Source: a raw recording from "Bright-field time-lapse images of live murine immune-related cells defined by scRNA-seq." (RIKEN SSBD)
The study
The depositors filmed single live mouse cells in bright field, then isolated each with an automated cell picker and profiled it by single-cell RNA sequencing, which gave the cell its type. One set covers three cell lines (T cell, leukemia, hematopoietic progenitor), the other primary blood mononuclear cells.

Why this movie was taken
It is one recording of many in a collection pairing label-free movies with sequenced cell types, and was not chosen for any event. This cell was typed as the hematopoietic progenitor line; the lines were apparently imaged as a mixture (inferred from the file name). Single greyscale panel, one focal plane, Nikon Ti2-E inverted microscope, 20x objective. Brightness is optical contrast and depends on focus; there is no reporter. 30 frames, 1 min apart, 0 to 29 min. The field is a 32 x 32 µm crop, enlarged 4x (bicubic) from 100 x 100 px, so 0.08 µm per pixel as shown but no finer real detail than 0.32 µm. Contrast is fixed; no frames were dropped or averaged. The crop appears re-centred on the cell in each frame (inferred), so travel cannot be read. No treatment or stimulus is recorded; medium, temperature and substrate are unknown.

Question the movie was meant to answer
No specific question is stated; what do the outline, size and internal texture of this cell do, if anything, over 29 min?

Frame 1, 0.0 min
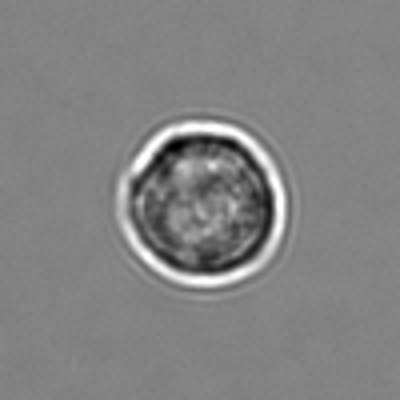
This is a single hematopoietic progenitor-line cell, a blood precursor that normally grows loosely attached or in suspension. Its near-round form, about 11-13 µm across, fits a cell whose contractile actin-myosin cortex holds the plasma membrane under tension against internal pressure, with little sign of spreading on the substrate. In cells of this kind, a large nucleus typically fills much of the volume, and mitochondria, vesicles and granules crowd the remaining cytoplasm. Here the mottled interior probably reflects nucleus and organelles overlapping in one focal plane; I cannot draw a nuclear boundary or identify any single grain, and no condensed chromosome plate is evident.

The cell looks intact: its edge is continuous and refracts light strongly, as expected where a membrane encloses dense cytoplasm. The outline is not perfectly round, however. One flank is flattened and ends at a small notch, beside which a low bulge has a fainter rim. This may be a shallow bleb, where membrane lifts off a weakened cortex, or a small actin-driven ruffle; one frame cannot separate them.

With no stimulus recorded, the movie probes resting behaviour: whether the cortex remodels this outline, whether volume holds, and how the organelles rearrange over 29 min.

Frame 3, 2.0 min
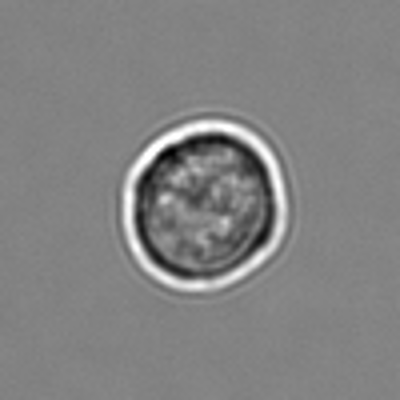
The progenitor is reshaping its surface within a minute or so, so its cortex is active at rest. The notch and faint-rimmed bulge are gone by 1 min, when the outline instead carries a blunt corner between flattened sides. By 2 min that corner has rounded off and a different, opposite flank has flattened, leaving the cell very slightly elongated. Probably actomyosin tension rises and relaxes locally as actin turns over, so each deformation is short-lived. This speed suits a small bleb being pulled back, but a ruffle can fold away just as fast. A loosely held cell could also have rolled, carrying the notch out of the focal plane.

The cell's projected size barely changes, giving no sign of swelling or shrinkage. I cannot follow any single grain by eye, but the interior is not wholly reshuffled: much of its coarse pattern carries over to 1 min, and the 2 min pattern fits best if the cell has turned in the image plane by roughly 30°. Such a turn keeps the same rim in profile, so it would move the flattened flanks around the cell rather than hide them. Organelle movement, tilt and small focus shifts probably account for the rest of the change.

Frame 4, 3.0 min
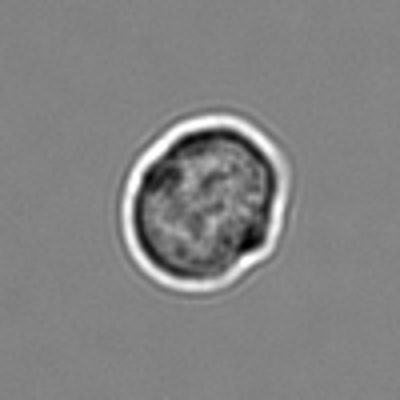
The progenitor's cortex is deforming further: the flank that was merely straight a minute ago is now drawn into a shallow dent, with a small blunt lobe beside it. On the opposite side, a flank that was already slightly flat has become a little more so. Local actomyosin contraction probably pulls the dent inward, while cytoplasm pressed toward a softer stretch of cortex fills the lobe. A small bleb or an actin-driven fold could look the same, as could a rolling cell turning an existing dent into profile. Because this site built up over two frames, my earlier remark that each deformation is short-lived was too general.

Paired dents could suggest an early cleavage furrow, but these are shallow and unequal, and I see no separated chromosome masses, so division is not supported.

The strong dark patch inside the lobe may be refraction at its curved surface rather than an organelle cluster. Overall size stays similar, with no clear sign of volume change.

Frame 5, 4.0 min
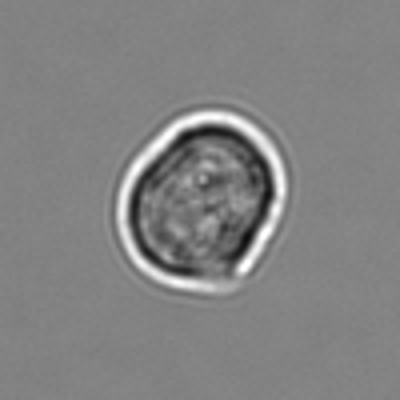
The progenitor has flattened the lobe it raised a minute ago, and its surface now gives way just beside it. The lobe's flank is almost straight and ends at a sharp notch near the former dent. On the notch's other side lies a low bulge with a weak rim, much like the arrangement at 0 min. Probably actomyosin pulled the lobe back, while pressure pushed membrane out over a neighbouring weak patch of cortex. A bleb holding thin, organelle-poor cytoplasm would have such a faint edge, but so would a thin ruffle or an edge tilted out of focus. The coarse interior pattern carries over from 3 min with little turning, which makes a large roll less likely here.

The cell has also lengthened, from about 13.1 by 12.1 µm at 2 min to 13.8 by 11.6 µm, with the straight flanks along its sides. The flank opposite the notch stays flat without deepening, so an elongated cell under side-to-side tension fits better than a cleavage furrow. The dark patch vanished with the lobe, supporting refraction, though organelles could have moved. A small bright spot inside may be a vesicle or granule. Projected area is about 3% larger, too small a change to read as swelling.

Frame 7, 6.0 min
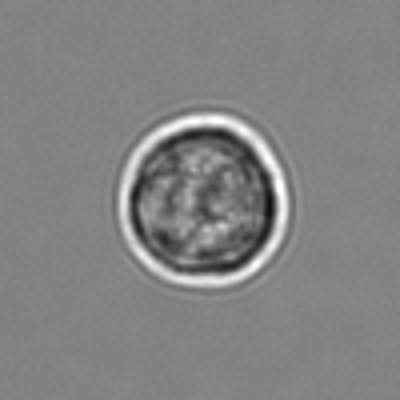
The progenitor has smoothed its surface and relaxed toward a sphere. By 5 min the notch and faint-rimmed bulge are gone, leaving a continuous, clearly elongated oval of about 13.6 by 11.5 µm. By 6 min the cell is nearly round, about 13.1 by 12.7 µm, with only shallow flat stretches. Probably the cortex regrew beneath the bulge and actomyosin drew it in, after which more even tension rounded the cell. In other cells, blebs are retracted over about 1-2 min [PMC4632591], which fits this pace, although a ruffle could fold back as quickly. Rolling remains a real alternative: it could hide the notch and then show an oval cell end-on.

The projected area rises by only about 3% as the cell rounds, so this looks like a change of shape rather than swelling. The loss of both the elongation and the opposite flattened flank argues further against a cleavage furrow. Small bright spots near the middle at 5 min may include the earlier granule, but I cannot follow them to 6 min, when the interior texture is again rearranged.

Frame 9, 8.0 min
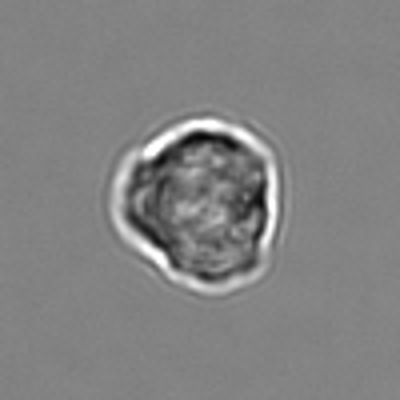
The progenitor has broken out of its rounded state into its strongest deformation so far, with its cortex yielding at several sites at once. At 7 min it raised one small, blunt corner beside a shallow dent. By 8 min a broad lobe bulges from the opposite side, set off by a sharp notch, and a smaller, faint-rimmed bulge has formed elsewhere, while the flanks between are straight or pinched.

Actomyosin is probably squeezing those flanks and driving cytoplasm out where the cortex is weak or detached. A curved line across the base of the lobe could be the old cortex left beneath a bleb, or the nuclear edge or a membrane fold. Actin-driven ruffles remain possible; rolling alone explains so many simultaneous bulges less easily.

The projected area is similar or slightly smaller, so swelling is unlikely. Apoptotic blebbing can begin this way, but I see no clear shrinkage or fragmentation, and earlier deformations reversed.

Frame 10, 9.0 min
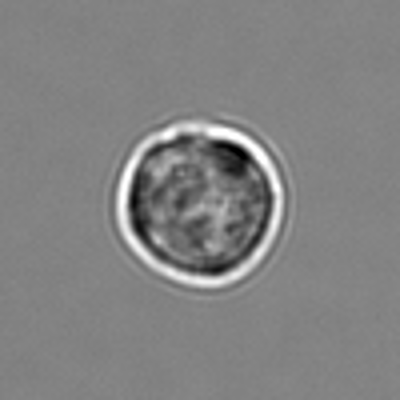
The progenitor has pulled its bulges back within a minute and rounded up for the second time since 6 min, so even its strongest deformation was reversible. The broad lobe, its notch, the smaller bulge and the pinched flanks are gone, leaving an almost circular outline. Probably actin re-formed a cortex beneath the bulging membrane, myosin drew it in, and tension evened out around the cell. The curved line across the lobe's base has also disappeared, which fits old cortex dismantled under a retracting bleb but does not exclude a membrane fold. Folding ruffles, or rolling that carried bulges out of profile, could contribute.

One low, faint-rimmed bulge with a small step at its edge now interrupts a stretch that was strongly rimmed a minute ago. It is probably a new bleb, though a turning cell could have carried the shrunken remnant of an old one there. The dark patch nearby lies under a smooth edge, so lobe curvature does not easily explain it; crowded organelles or out-of-focus surface relief could.

Projected area is about 4% smaller, which a rounder, taller cell could show without losing volume, and this recovery weakens the apoptotic reading.

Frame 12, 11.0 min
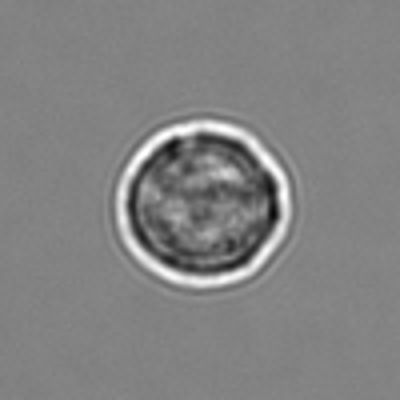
The progenitor's cortex has cycled again, from nearly even tension to one new, modest bulge. By 10 min the faint-rimmed bulge has gone, leaving a rounded outline with a low cap on each of two opposite sides and straighter flanks between. By 11 min those caps have mostly evened out, and a blunt lobe stands out on a third side between two straightened flanks. Actomyosin is probably tightening those flanks and pushing cytoplasm toward a softer stretch, though an actin-driven fold could look alike.

The cell is probably also turning in the image plane, by about 20° each minute in the same sense: a pale interior patch and the dark band beside it are carried round together from 9 to 11 min. The small break now beneath the rim therefore need not lie on the same cortex as the faint bulge at 9 min, although it occupies nearly the same place. The dark patch had faded by 10 min, and such a turn would bring its site close to the new lobe, which has a dark edge beneath it; surface relief fits this better than crowded organelles, but a single shaded region carried round is possible.

The dark band is diffuse and present at both 10 and 11 min, so I do not read it as a chromosome plate. Projected area differs by only a few per cent, and this deformation is milder than the one at 8 min, so nothing suggests progressive blebbing.

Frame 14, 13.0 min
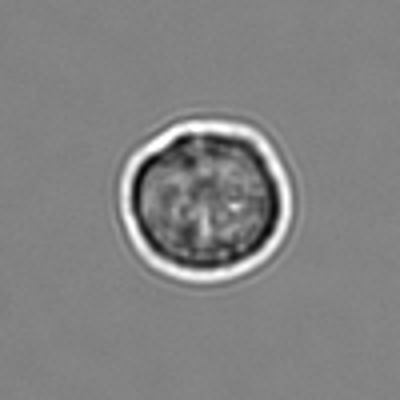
The progenitor has shifted its cortical activity from one side to another. By 12 min it has drawn in the lobe, its straight flanks have rounded out, and a small peak has risen beside the earlier break beneath the rim. By 13 min a broad low cap occupies this region, bounded by a shallow dent and a straightened flank. Probably actomyosin tightened on either side while cytoplasm pressed into a softer stretch between, although an actin-driven fold could produce the same shape.

The interior pattern suggests that the cell turned in the image plane by about 30° to 12 min, still in the same sense, and then swung back by about 40° to 13 min. Allowing for the first turn, the peak rises close to where the break was carried, so that break may have marked a weak spot. After the swing back, the peak's site should lie at the dented edge of the cap, so the cap has probably formed on neighbouring cortex rather than by simple growth of the peak.

A dark patch again lay beneath the peak, supporting surface relief. The bright streak at 13 min resembles a paler one at 12 min carried round with the cell; it and the bright grain could be vesicles or membrane folds. The diffuse band seen at 11 min is not evident by 13 min, giving no support for a chromosome plate. Projected area is about 3% smaller than at 11 min.

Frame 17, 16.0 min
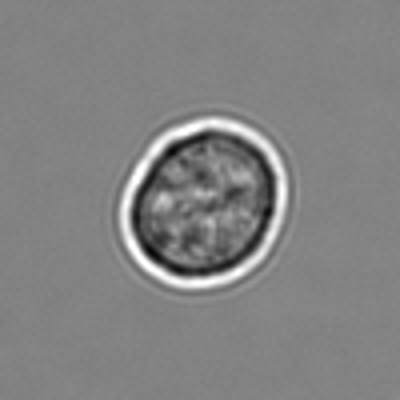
The progenitor keeps deforming in the same sector for another two minutes, then smooths it. By 14 min the shallow dent beside the broad cap has sharpened into a step, as expected where membrane bulges beyond a still-anchored edge of cortex. The interior pattern carries over from 13 min with almost no turn, so this step probably sharpened in place. By 15 min the cap is lower and its rim much fainter, with a small bright knot at the step. By 16 min the rim is continuous again, and the cell is an oval of about 13.4 by 11.8 µm with a flattened flank beside the former step.

Probably cortex regrew under the bulge and myosin drew it in. Activity in this neighbourhood since 12 min outlasts a typical small bleb in other cells, so this may be repeated blebbing over nearby weak spots, or a slower actin-driven fold. The faint rim could mean thin cytoplasm or an edge tilted out of focus. From 15 to 16 min the interior pattern changes more completely than between most other neighbouring minutes, so the cell may have rolled then and carried the step out of profile instead of closing it; rapid internal movement or a focus change could also do this.

The bright grain and streak cannot be followed beyond 13 min, and projected area changes little.

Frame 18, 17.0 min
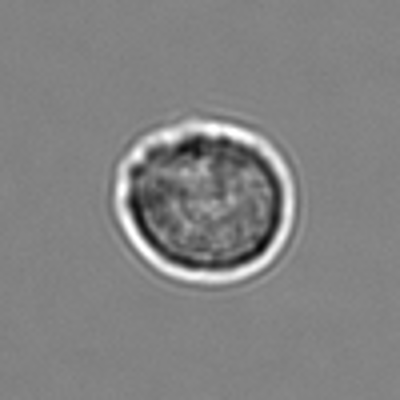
The progenitor's cortex has become active again after only about a minute of quiet, now in a finer pattern. Along the flank that was flattened at 16 min, the smooth rim has broken into several small scallops, with dark indentations beneath, while the rest of the outline stays smooth. This surface is therefore clearly uneven: one sector is crumpling or bulging while tension holds the remainder taut.

The scallops could be a cluster of small blebs over weakened cortex, actin-driven ruffles, or surplus membrane wrinkling after the earlier bulge was drawn in. Their close spacing makes ruffles or wrinkles at least as likely as one large bleb. The site may be the one active from 12 to 15 min, but the cell's long axis has also turned, so rolling could have brought a different patch into profile.

The interior now looks finer-grained, which a small focus shift could also produce. Projected area is similar, and the confined, small bumps do not suggest apoptotic fragmentation.

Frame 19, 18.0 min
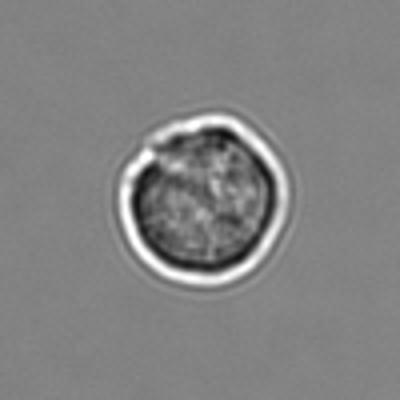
The progenitor has gathered its scattered surface bumps into one sharper deformation in the same sector, so the unevenness at 17 min was not fleeting. Most scallops have merged or smoothed out, leaving a notch with a bright knot and, beside it, a low, faint-rimmed bulge that rises to a blunt corner. The flank beyond that corner has straightened, while the far side stays smoothly rounded.

Probably actomyosin is tightening that flank and holding the notch while membrane lifts over weaker cortex between them. The resemblance to the step and knot at 15 min favours a recurring weak site, although rolling could have returned an old fold to profile. Scallops coalescing into a bleb or surplus membrane gathering into an actin-driven fold would look alike.

The bright grain just inside the notch could be a vesicle or infolded membrane. The oval has become rounder with projected area about unchanged, so this looks like redistribution of the same volume, or a turn, rather than swelling.

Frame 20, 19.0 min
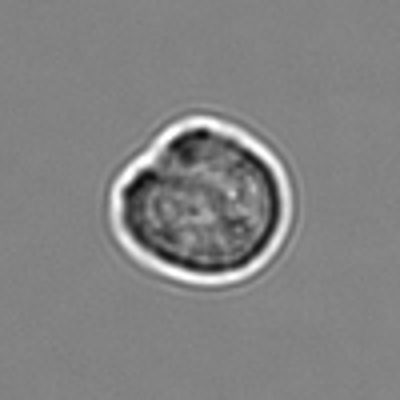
The progenitor has drawn its notch into a broader dent and now bulges on both sides of it, so the active sector is still deforming rather than closing. The low, faint-rimmed bulge at 18 min has become a rounded lobe with a strong, continuous rim, while the smooth shoulder across the dent has pushed out into a blunt corner. The flanks beyond both bulges have straightened.

Probably cortex remains anchored or contracts at the dent, while pressure moves cytoplasm into softer stretches beside it. The firmer rim could mean that the lobe has filled or regained cortex, or simply tilted into focus; an actin-driven fold or a partial roll could also contribute. With no matching dent opposite, this is not a convincing cleavage furrow.

The bright knot is gone, and the grain inside the notch can no longer be identified, which fits folded membrane opening out but does not exclude a moving vesicle. The cell is slightly wider, but the dent offsets some of this, so I see no clear swelling.

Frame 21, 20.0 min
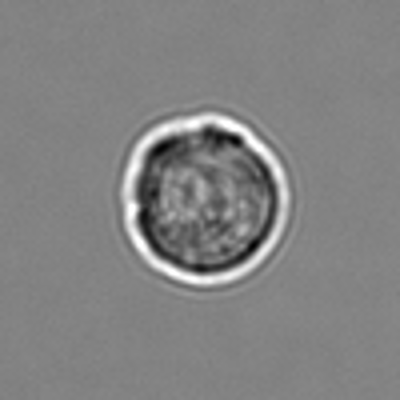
The progenitor has rounded up again within a minute, drawing in the lobe and blunt corner that flanked its dent. The dent has filled to a very shallow dip, leaving a nearly circular outline. Probably the contraction holding the dent relaxed while actomyosin tension evened out around the cell, letting cytoplasm flow back from both bulges. A furrow committed to division would be expected to deepen, so this reversal further weakens that reading.

The cell also turned in the image plane, by about 30°. The coarse interior pattern and the two dark patches that lay beneath the dent's shoulders are carried round together, keeping their spacing, with the shallow dip still between them. The dent therefore filled while still in profile and was not simply rolled out of sight. The small peak over one of these patches is probably the remnant of the lobe.

The cortex is still not uniform: a separate flank carries a bright knot next to a slightly fainter-rimmed stretch, which could be a small bleb, an actin-driven fold or surplus membrane wrinkling as the bulges shrank.

The cell's longest dimension falls from about 13.7 to 12.9 µm and its projected area by about 3%. Rounding into a taller shape could explain this without volume loss.

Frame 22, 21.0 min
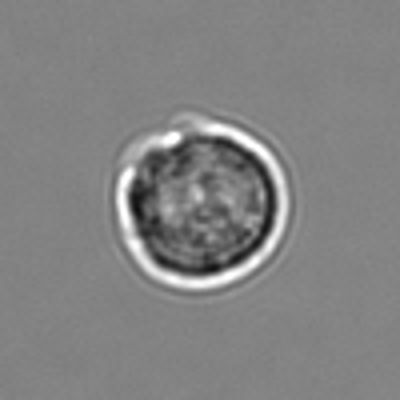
The progenitor's quiet spell has lasted about a minute: its surface now lifts at two neighbouring sites while the rest of the outline stays smooth and taut. Two low, faint-rimmed bulges flank a bright knot set inward, along a flank that was smooth and strongly rimmed at 20 min. The small peak and its dark patch nearby have gone.

Probably the cortex stays anchored at the knot while pressure lifts membrane on either side. Beneath the bulge nearer the former peak, the dark margin of the cell body continues unbroken, as expected if a thin, organelle-poor bleb sits outside the old cortex. A thin actin-driven ruffle rising past the cell's edge would look the same, and rolling could have brought either into profile.

The weak rim need not mean a ruptured membrane, because the interior keeps its contrast and the cell has not collapsed. Projected area is similar or slightly larger, so the small decrease at 20 min was probably a shape change rather than lasting volume loss.

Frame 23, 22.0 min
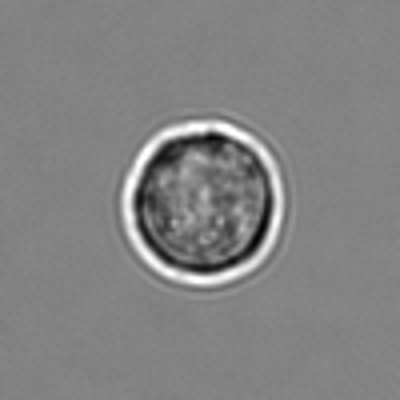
The progenitor has drawn in both faint-rimmed bulges within a minute and regained its nearly circular form, much as it did at 9 and 20 min. The bright knot between them is gone, and a strong, continuous rim now runs along that flank. Probably actin rebuilt a cortex beneath the lifted membrane and myosin pulled it back, after which tension evened out around the cell. Thin ruffles folding down would look the same, and a roll could have carried the bulges out of profile.

The sector is not perfectly smooth: a tiny nick remains in the rim's inner edge, with dark patches beneath it and along the adjoining flank, perhaps surplus membrane left wrinkled by retraction.

The cell is about 0.5 µm narrower on average and its projected area, excluding the faint bulges, is about 6% smaller, so losing the bulges alone does not explain it. This is the smallest projection so far, and a larger drop than those on rounding at 9 and 20 min. The cell widened again after those, so rounding into a taller shape is likelier than lasting volume loss, though a small focus change could exaggerate the drop. The continuous rim also supports an intact membrane at 21 min.

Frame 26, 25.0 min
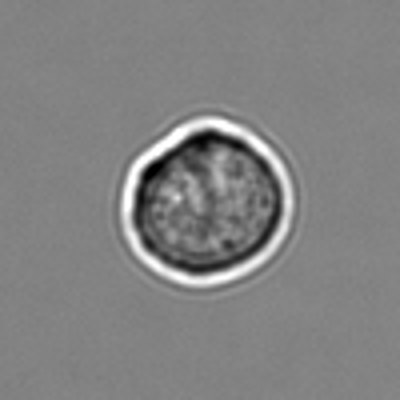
The progenitor's cortex leaves its rounded state again, this time by drawing one flank inward rather than lifting a thin bulge. By 23 min a different flank had flattened and part of the rim had weakened slightly. By 24 min these had evened out, leaving a small blunt corner elsewhere. At 25 min a flank already rather straight has sunk into a shallow dent between two blunt corners, much as at 19 min. Actomyosin is probably tightening the dent and pressing cytoplasm into softer cortex on each side. The strong, continuous rim fits cortex-backed lobes better than thin blebs, but actin-driven folds or rolling remain possible.

The opposite flank is straighter but not indented, so a cleavage furrow is still unsupported. Dark patches again sit beneath the corners, as expected from surface relief. The cell regained about 0.4 µm in mean width over three minutes, roughly half of it by 23 min, and nearly all of the projected area lost at 22 min; along its new long axis it gained nearly 1 µm. This supports rounding rather than lasting volume loss at 22 min. The bright grain inside cannot be matched to earlier ones.

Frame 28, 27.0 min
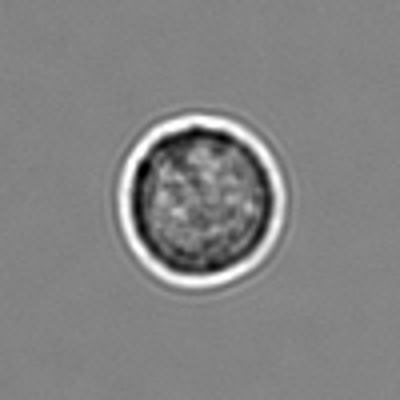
The progenitor has released its dent in stages and rounded up again. By 26 min the dent had filled to a nearly straight flank with a thinner, uneven rim, while the dark patches beneath its two corners kept their spacing and a different flank straightened. By 27 min the outline is nearly circular, with a small inner nick and one reduced dark patch on this side. Probably the contraction holding the dent relaxed first, and cortical tension then evened out; the uneven rim may be a shallow fold or briefly detached membrane.

Two pale streaks with a darker strip between them persist from 25 to 26 min and can be found again at 27 min, carried round with the rest of the coarse interior. They show the whole cell turning in the image plane, about 12° one way in the first minute and nearly 30° back in the second. Such turns keep the same rim in profile, and the dent's dark patches shift in the same sense, so the dent filled on the cell and was not simply rolled out of sight. The streaks could be a nuclear fold, organelles or surface relief. A loosely held cell could be rocked by fluid or by its own shape changes; the movie does not say which.

Projected area is about unchanged, and the dent's reversal again gives no support for division.

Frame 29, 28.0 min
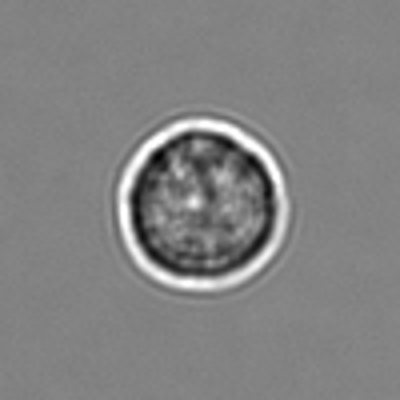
The progenitor stays close to round for a second minute, but its cortical tension is already slightly uneven again. The inner nick has smoothed out, and a very shallow dip has formed on the flank close to the former dent, between two low rounded shoulders. Farther round, past one shoulder, the outline pushes out slightly under a thinner, fainter rim. Actomyosin is probably tightening the dip while pressure lifts softer cortex nearby, although a slight fold or tilt could do the same. These changes are much milder than the dent at 25 min.

Inside, the two pale patches again flank a darker strip. They line up with the streaks at 25 to 27 min once the cell has turned back in the image plane by about 20°, so they are probably the same structure, and the cell is rocking to and fro rather than rolling over. Much of the interior layout has therefore lasted at least three minutes. A brighter spot beside the strip was not evident before and could be a vesicle or granule, or light focused by the rounded cell. Projected area is about 2% larger, so there is no clear sign of volume change.

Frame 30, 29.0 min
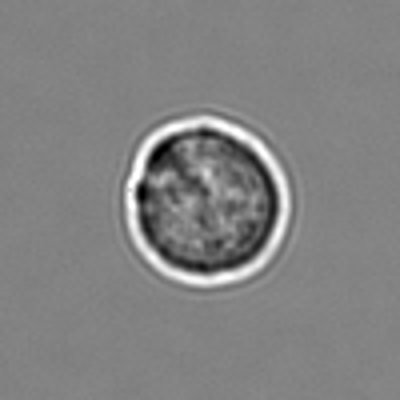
The progenitor ends the recording with its cortex still active. The shallow dip of 28 min has filled to a nearly straight flank, and the fainter rim farther round has firmed up. A small dent has appeared, with a little bump beside it, and blunt corners have formed at two nearly opposite points. Actomyosin probably pinches the dent while pressure lifts softer cortex next to it; a small fold would look similar. Dark patches underlie the bump and the shoulder across the dent, again fitting surface relief.

The dark strip between paler patches, now running inward near the dent, matches the strip of 28 min turned by nearly 30° in the image plane, and the rest of the interior turns with it. Allowing for the turns since 25 min, the new dent lies within about 1.5 µm of the dent seen then, so this may be one weak or tense stretch of cortex acting again. The cell's mean width is about 0.3 µm smaller and its projected area about 5% smaller, within the earlier reversible range.

Over 29 min, the cell repeatedly deformed and rounded up, usually within minutes, without sustained swelling, fragmentation or a persistent furrow. This fits a living cell with a restless cortex that also rocks in place, although bright field cannot separate blebs from ruffles.

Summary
This hematopoietic progenitor-line cell is probably shaped by a balance between internal pressure and a contractile actin-myosin cortex under its membrane. Where the cortex tightens, the surface dents; where it softens or detaches, cytoplasm can push out a lobe or bleb. Actin-driven folding could produce similar shapes.

The cell began near-round with a notch and a faint-rimmed bulge, then repeatedly deformed and recovered. It lengthened to about 13.8 by 11.6 µm at 4 min and was nearly round by 6 min. It deformed most strongly at 8 min, with several bulges and pinched flanks, and had largely rounded by 9 min. From 12 to 15 min one sector bulged, then looked smooth at 16 min. Scallops at 17 min gave way to a notch and then a broad dent at 19 min, which had nearly filled by 20 min. Two faint bulges at 21 min were lost by 22 min. A dent at 25 min released by 27 min, and a small one had formed at 29 min. The cell also turned in the image plane, most clearly by about 30° between 19 and 20 min and to and fro from 25 to 29 min. It showed no sustained swelling, fragmentation or persistent furrow.

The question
The movie answers this partly. The outline clearly changes within a minute: compare 8 with 9 min, 19 with 20 min, and 21 with 22 min. Measured to the bright rim, the cell stays 12.3-12.9 µm in equivalent diameter. Its projected area varies by about 10% between extremes (largest at 4 and 6 min, smallest at 22 min) with no lasting trend. Volume is not measured, because height is unseen. The interior looks different in nearly every frame, but not all of this is reshuffling: between several neighbouring minutes the coarse pattern persists and is carried round by 10-40° turns. A strip between two pale patches can be traced from 25 to 29 min. Single grains cannot be followed for long, and around 15-17 and 22-23 min the match is lost, so rolling, internal movement or focus change may act there. The movie cannot settle whether bulges are blebs or ruffles. It also cannot connect this behaviour to cell type: two other progenitor cells in the same set range from similarly round to carrying a large lobe.

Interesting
1. Deformations may recur on the same cortex. Allowing for the turns, the dent at 29 min lies within about 1.5 µm of the one at 25 min, and the knot at 21 min is close to the filled dent of 19 min. This could mean a lasting polarity or weak cortex. Confidence is moderate that these pairs share a sector and low for the whole movie, since the cell's orientation is lost at times. Test: image labelled actin, myosin and a fixed surface mark in three dimensions.

2. At 21 min the cell's dark margin continues beneath a faint bulge, and at 8 min a curved line crosses a lobe's base. Both could be old cortex left under a bleb. Confidence is low to moderate. Test: film membrane and actin every second; a new bleb should initially lack actin, whereas a ruffle should contain it.

3. The cell turns to and fro in place instead of spinning steadily. It could be a loosely tethered cell rocked by fluid, or one pushed by its own shape changes. Confidence is moderate to high that it turns and low on the cause. Test: compare turns of neighbouring cells and of beads in the same field, with and without myosin inhibition.

4. The projected area falls by about 3-6% on some roundings (9, 20 and 22 min), then recovers. The cell may become taller at constant volume, though it was large when round at 6 and 28 min, so the link is not consistent. Confidence is moderate that the area changes and low on volume. Test: measure volume by fluorescence exclusion.

